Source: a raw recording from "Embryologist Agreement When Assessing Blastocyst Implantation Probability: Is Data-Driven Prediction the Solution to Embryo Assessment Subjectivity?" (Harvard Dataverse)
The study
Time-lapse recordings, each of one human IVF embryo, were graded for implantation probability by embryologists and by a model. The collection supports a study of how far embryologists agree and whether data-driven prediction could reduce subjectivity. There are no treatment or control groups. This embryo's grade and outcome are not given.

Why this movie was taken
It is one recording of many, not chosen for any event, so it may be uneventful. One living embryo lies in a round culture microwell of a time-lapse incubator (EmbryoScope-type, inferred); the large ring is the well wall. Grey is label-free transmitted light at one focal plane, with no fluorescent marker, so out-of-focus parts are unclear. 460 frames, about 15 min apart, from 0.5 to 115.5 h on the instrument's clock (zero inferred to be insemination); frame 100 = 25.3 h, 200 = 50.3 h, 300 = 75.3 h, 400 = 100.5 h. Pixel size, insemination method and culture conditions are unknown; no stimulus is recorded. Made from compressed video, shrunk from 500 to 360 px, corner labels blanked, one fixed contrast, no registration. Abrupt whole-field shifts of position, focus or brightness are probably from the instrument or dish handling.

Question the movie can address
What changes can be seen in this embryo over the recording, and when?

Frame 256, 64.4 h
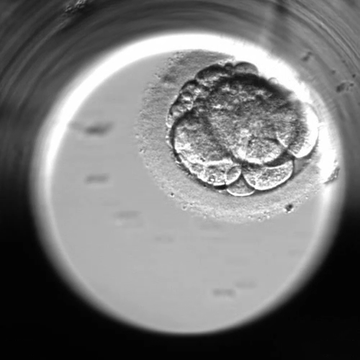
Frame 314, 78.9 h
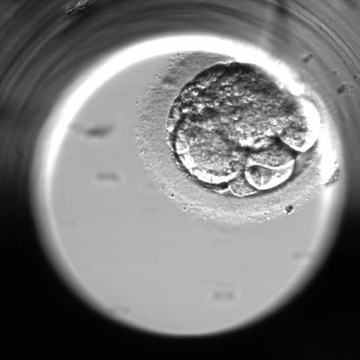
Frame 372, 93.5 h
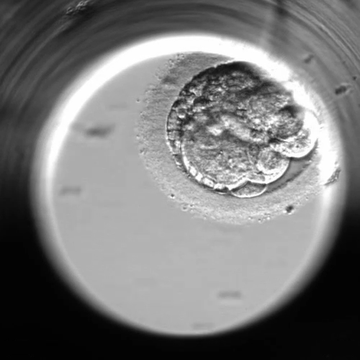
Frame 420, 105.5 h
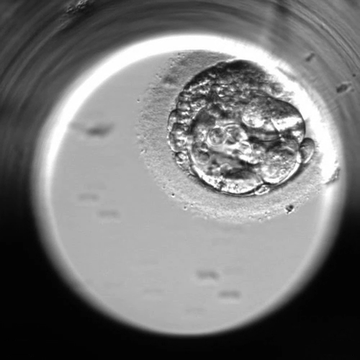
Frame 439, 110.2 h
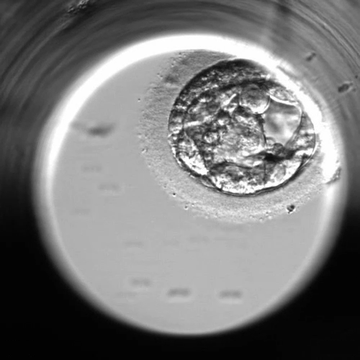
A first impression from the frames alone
Embryo cavitates on day 5 although it seems to have far too few cells for most of days 3 and 4. From 64.4 to about 93 h the focal plane shows only a handful of large bodies. More small cell-like bodies appear only around 95-99 h, contacts flatten by about 101.5 h, and clear spaces are present by 103.5 h. So roughly ten hours separate a few-cell appearance from cavitation. Work in other mammalian embryos suggests that cavitation timing can follow a developmental clock more than cell number; this embryo may be a natural human case. The inference depends on how many cells are hidden out of plane.

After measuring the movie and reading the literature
Embryo shows a day-long lull before its cavity
One human embryo that looked as if it had only a few cells had already gone through about three rounds of division, then showed no strong division-like movement for about 22 hours and began to form its fluid cavity about 12-14 hours after activity resumed, which is slow but within published variation.

The deciding test, counting nuclei through the depth of this embryo, cannot be run: one focal plane was deposited, and the upper right is blurred by the well wall. The claim that cavitation ran ahead of cell number is therefore untested.

The first reader saw a handful of large bodies from 64 to 93 h and a cavity soon after. The bodies are there, but the embryo was not stuck at a very low number. After a first cleavage at about 31-36 h and a second round at 41-43 h, a third round of activity is spread over 55-69 h. Two cleavages are in plain view, the left cell at 58 h and the right at 61 h; the upper mass and remaining cells reorganise at 64 and 68.5 h. About four bodies thus became at least six, and six to eight is a fair inference for 69 h, near a usual day-3 number.

What stands out is the lull that follows. Whole-embryo movement shows no burst from 69.7 to 91.9 h at three of three thresholds, and at the strictest threshold the lull is present in four of four quadrants, lasting 22.5-24.6 h. None of three siblings has a gap beyond 16.3 h by the same measures. Some results go the other way. At a looser threshold three of four quadrants show weak activity in the lull, the upper right could conceal a division, and a rounded outline appears there at 84.9 h. Divisions resume by 92 h, contacts flatten near 101 h, clear wedges appear at about 103 h, and a definite cavity at 108-110 h.

Fluid came 11.5-13.5 h after activity resumed, sooner than in three of three siblings by an approximate comparison, and one sibling resumed earlier yet cavitated some 15 h later. That fits no strict dependence on cell number, but onset also ranged over about 97-120 h, which fits no fixed clock. Four embryos without counts cannot choose.

The pattern is known. In 101 time-lapsed human embryos, division-free periods before the fourth round averaged 12-17.5 h by cleavage type and 21.3+/-9.2 h in a slow subgroup, with 16 cells as late as 94-110 h and blastocysts or early cavities among the slow ones (PMC5081708). Poor-quality embryos with four or five cells on day 3 blastulate in about 34-44% of cases (PMC4248145), while low counts go with later blastocysts (PMC11527635).

Verdict: the lull is largely confirmed, the severe cell deficit is not, and the clock reading is unsupported. The original focal stacks at 69, 80, 91 and 104 h would settle the count. The source paper was not available.

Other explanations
1. Some divisions went on unseen at 70-91 h, so cell number was higher and the lull shorter. For: the small sensitivity margin at upper right, the rounded outline at 84.9 h, and the slow rise in activity. Against: the in-focus cells do not divide until 92 h and no quadrant passes 1.5x. About 20%.
2. Cavitation follows a developmental clock rather than cell number (first reader). For: spaces came 11.5-13.5 h after activity resumed, against about 19 h (MCJN), 32-34 h (LKBG) and 42 h (QJED) from the end of a gap at about 64.7-78 h; QJED resumed about 14 h earlier yet cavitated about 15 h later. These intervals rest on by-eye onsets, and matching waves between embryos is inferred. Against: onset ranged over about 97-120 h in 4 embryos, so time since insemination alone does not fix it. The needed test, nuclei counted at cavitation, cannot be run here. About 7%.
3. The large bodies were anucleate fragments. Against: 2 of them visibly cleave and a blastocyst forms. About 1%.

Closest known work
Nearest, opened: PMC5081708, time-lapse of 101 human embryos timed to the 16-cell stage. Same: long division-free intervals before the fourth wave, 16 cells as late as 94-110 h, and some of these embryos reaching blastocyst or starting cavitation. Differs: cavitation onset is not timed against cell number in the passages read. What is left as new: only one more example, without cell counts.
PMC4248145 (opened): poor-quality embryos with 4 or 5 cells on day 3 blastulated in 33.68% and 43.92%; 7-8 cells about 70%. No time-lapse.
PMC11527635 (opened): high-quality transferred blastocysts from <=6 day-3 cells were 68.2% day 5, versus 93.4% for 7-9 cells; low count goes with delay, which speaks against a pure clock.
PMC8489816 (opened): embryos with <6 day-3 cells, 42.48% blastulation.
PMC6955590 (opened): compacted morula at 90.4 h in the blastocyst group; here contacts flatten about 101 h.
Mouse work on cell number and cavitation was searched but nothing directly relevant was opened.

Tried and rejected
A low-texture measure of clear space rises only after about 111.5 h and misses cavities seen by eye, so it does not time onset. Counting nuclei was not possible. Splitting the embryo into quadrants to look for hidden divisions partly went against the reading at 1.35x. Repeated frames: 0 exact consecutive duplicates in 4 of 4 movies. The zona ring argues against drift. My earlier LKBG interval of 25-30 h was corrected to 32-34 h. Single-plane imaging could itself produce the few-cell look and hide divisions; compression and downscaling lower sensitivity. Every frame of the span was measured, so excerpting did not make the lull, though the pictures examined were sampled.

